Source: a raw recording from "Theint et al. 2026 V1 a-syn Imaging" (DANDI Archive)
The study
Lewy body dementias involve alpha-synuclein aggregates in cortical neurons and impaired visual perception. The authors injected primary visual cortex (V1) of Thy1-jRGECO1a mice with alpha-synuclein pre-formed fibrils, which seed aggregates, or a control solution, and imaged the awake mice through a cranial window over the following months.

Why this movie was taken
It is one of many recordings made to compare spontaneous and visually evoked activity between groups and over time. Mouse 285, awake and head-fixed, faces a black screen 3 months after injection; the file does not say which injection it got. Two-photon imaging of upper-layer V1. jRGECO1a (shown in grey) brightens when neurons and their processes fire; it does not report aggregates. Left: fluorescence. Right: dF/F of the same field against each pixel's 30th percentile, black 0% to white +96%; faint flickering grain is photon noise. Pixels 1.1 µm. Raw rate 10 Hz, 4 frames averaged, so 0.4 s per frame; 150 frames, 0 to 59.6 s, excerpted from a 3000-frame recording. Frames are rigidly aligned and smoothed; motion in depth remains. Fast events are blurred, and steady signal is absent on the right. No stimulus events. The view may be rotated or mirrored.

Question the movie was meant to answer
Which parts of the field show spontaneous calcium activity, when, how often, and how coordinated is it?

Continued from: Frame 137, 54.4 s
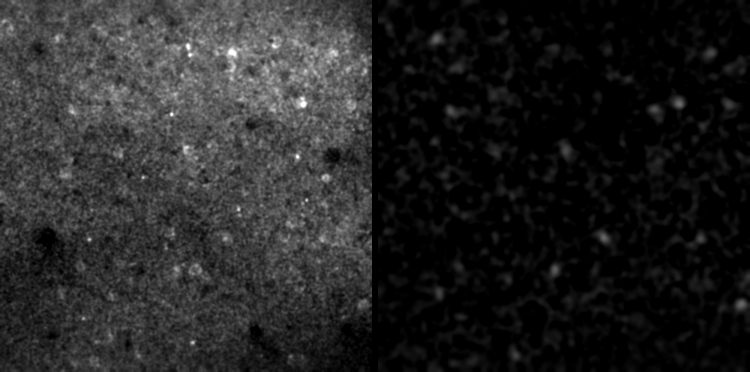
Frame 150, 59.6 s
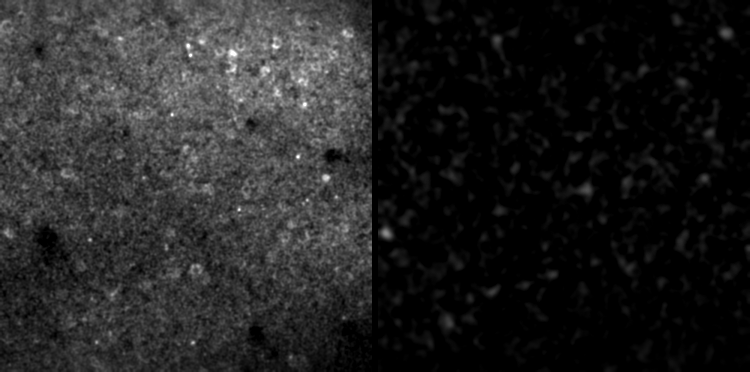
The population passes through further recruitments and ends the recording in another lull. At 54.8 s the slow-building neuron reaches the top of the dF/F scale again with a few weaker cells, and by 55.2 s only weak cells remain. By 56.0 s the neuropil rises across most of the field with several moderately active neurons, and one strengthens at 56.4 s; at 56.8 s the neuropil has fallen, yet a different neuron fires strongly in the lower field.

At 58.0 s widely separated neurons rise together, with a neuropil increase of up to about 10% in the upper half and none in the lower, so local excitation or uneven depth motion could contribute. By 58.8 s about six cells are clearly raised, mostly new, although the neuropil is low again. A corner neuron spans both moments and is only weakly raised now, which fits spiking ending and calcium being cleared. The one clearly active cell now is an edge cell that has just started, and several steady spots remain in focus.

Over this minute, spontaneous activity is sparse and field-wide, gathering at uneven intervals into partial ensembles with changing members. The largest and longest is at 12.8-17.2 s. Fluctuating recurrent drive or arousal probably sets these excitable periods, with each cell's own inputs selecting who fires.

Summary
Excitatory neurons in upper-layer V1 probably fire when fluctuating recurrent drive or arousal meets each cell's own inputs. Spikes admit calcium, and jRGECO1a reports it with a half-decay below 0.2 s in such mice [PMC6181368], so rises lasting a second or more mean continued spiking.

Activity began as small sets of neurons taking turns (0.0-12.0 s). A sustained excitable period followed (12.8-17.2 s): about 8 to 16 cells were raised per frame, members turned over cell by cell, and the neuropil stood about 10% above baseline for much of it. It collapsed at 17.6 s into near-silence by 19.6-20.0 s. Smaller recruitments came at 20.4, 28.0-30.8 and 33.6-34.8 s, separated by lulls at 24.0, 32.4-33.2 and 36.0 s. A second strong period ran from 37.6 to 39.2 s. Ensembles at 45.6 and 51.6 s and weaker recruitments at 56.0-58.8 s followed, with lulls at 44.4 and 50.4 s. The lulls at 20.0, 36.0 and 50.4 s were equally deep.

Some neurons returned many times. The most active soma of the first seconds led the recoveries at 20.4 and 24.8 s and fired again at 34.0, 42.8, 45.6 and 56.0 s; the slow-building cell fired at 16.8-17.6, 39.2, 51.6-52.0 and 54.8 s. The neuropil rose and fell with the number of active cells, over about 12% either way from its median. Compact spots and other quiet structures did not follow it in contrast, so it is mostly real activity rather than illumination or focus. The imaged plane did drift, probably in depth, mainly between 11 and 16 s, so cells before and after cannot be compared strictly.

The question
The movie answers it largely. Where: separated somata across the whole field, with occasional local groups in the brighter region (49.2 s), plus neuropil that usually changes field-wide. When and how often: sparse firing almost throughout, typically about five clearly active cells per frame, with ensembles of ten or more at 12.8-17.2, 37.6-39.2, 45.6 and 51.6 s and briefly at 0.0, 4.8 and 8.8 s. Spacing is uneven, with about 20 s between the two strongest periods. Individual episodes usually last one or two frames, and a few a second or more. How coordinated: moderately. Cell counts per frame vary about twice as much as when each cell's activity is shifted randomly in time, and the peaks at 12.8 and 15.6-17.2 s match or exceed nearly all such shuffles; excess coordination remains when that period is left out. Yet members start and stop separately (17.2, 37.6-38.0 s) and most neurons stay quiet.

Firing order within 0.4 s is unresolved, behaviour is not shown, and one mouse of unknown injection shows no fibril effect. Another 3-month recording of this mouse and one of another mouse have similar neuropil swings and coordination, so nothing here stands out as abnormal.

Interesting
1. Ensembles turn over as relays (12.8-17.2, 33.6-35.2 and 37.6-39.2 s). A shared excitable state may let different neurons cross threshold in turn. I am confident of the turnover and of coordination beyond chance, but not of its cause. The two strongest periods both come with a neuropil rise and a slight change in the imaged plane, which a movement of the mouse with raised arousal could explain. Faster imaging with pupil and running records could test it.

2. Close neighbours often fire separately. In one touching pair, one cell fires alone at 6.4-6.8 s, both at 12.8 s, and only the other at 13.6 and 16.4 s; a different adjacent pair stops at different times (17.2-17.6 s). They may have partly separate inputs. I am fairly confident of the different timing, less so of its cause, because depth may affect each cell differently. Volumetric imaging with a static second label, or paired recordings, would help.

3. Several compact spots stay bright through ensembles and lulls (0.0, 33.6 and 59.6 s) without matching dF/F. They may be lysosomal indicator, which forms unresponsive, LAMP-1-positive spots in V1 neurons expressing jRGECO1a [PMC4846379]. Their steadiness is clear; their identity is a guess. LAMP1 and phospho-synuclein staining of the same tissue, in both injection groups, could test it.

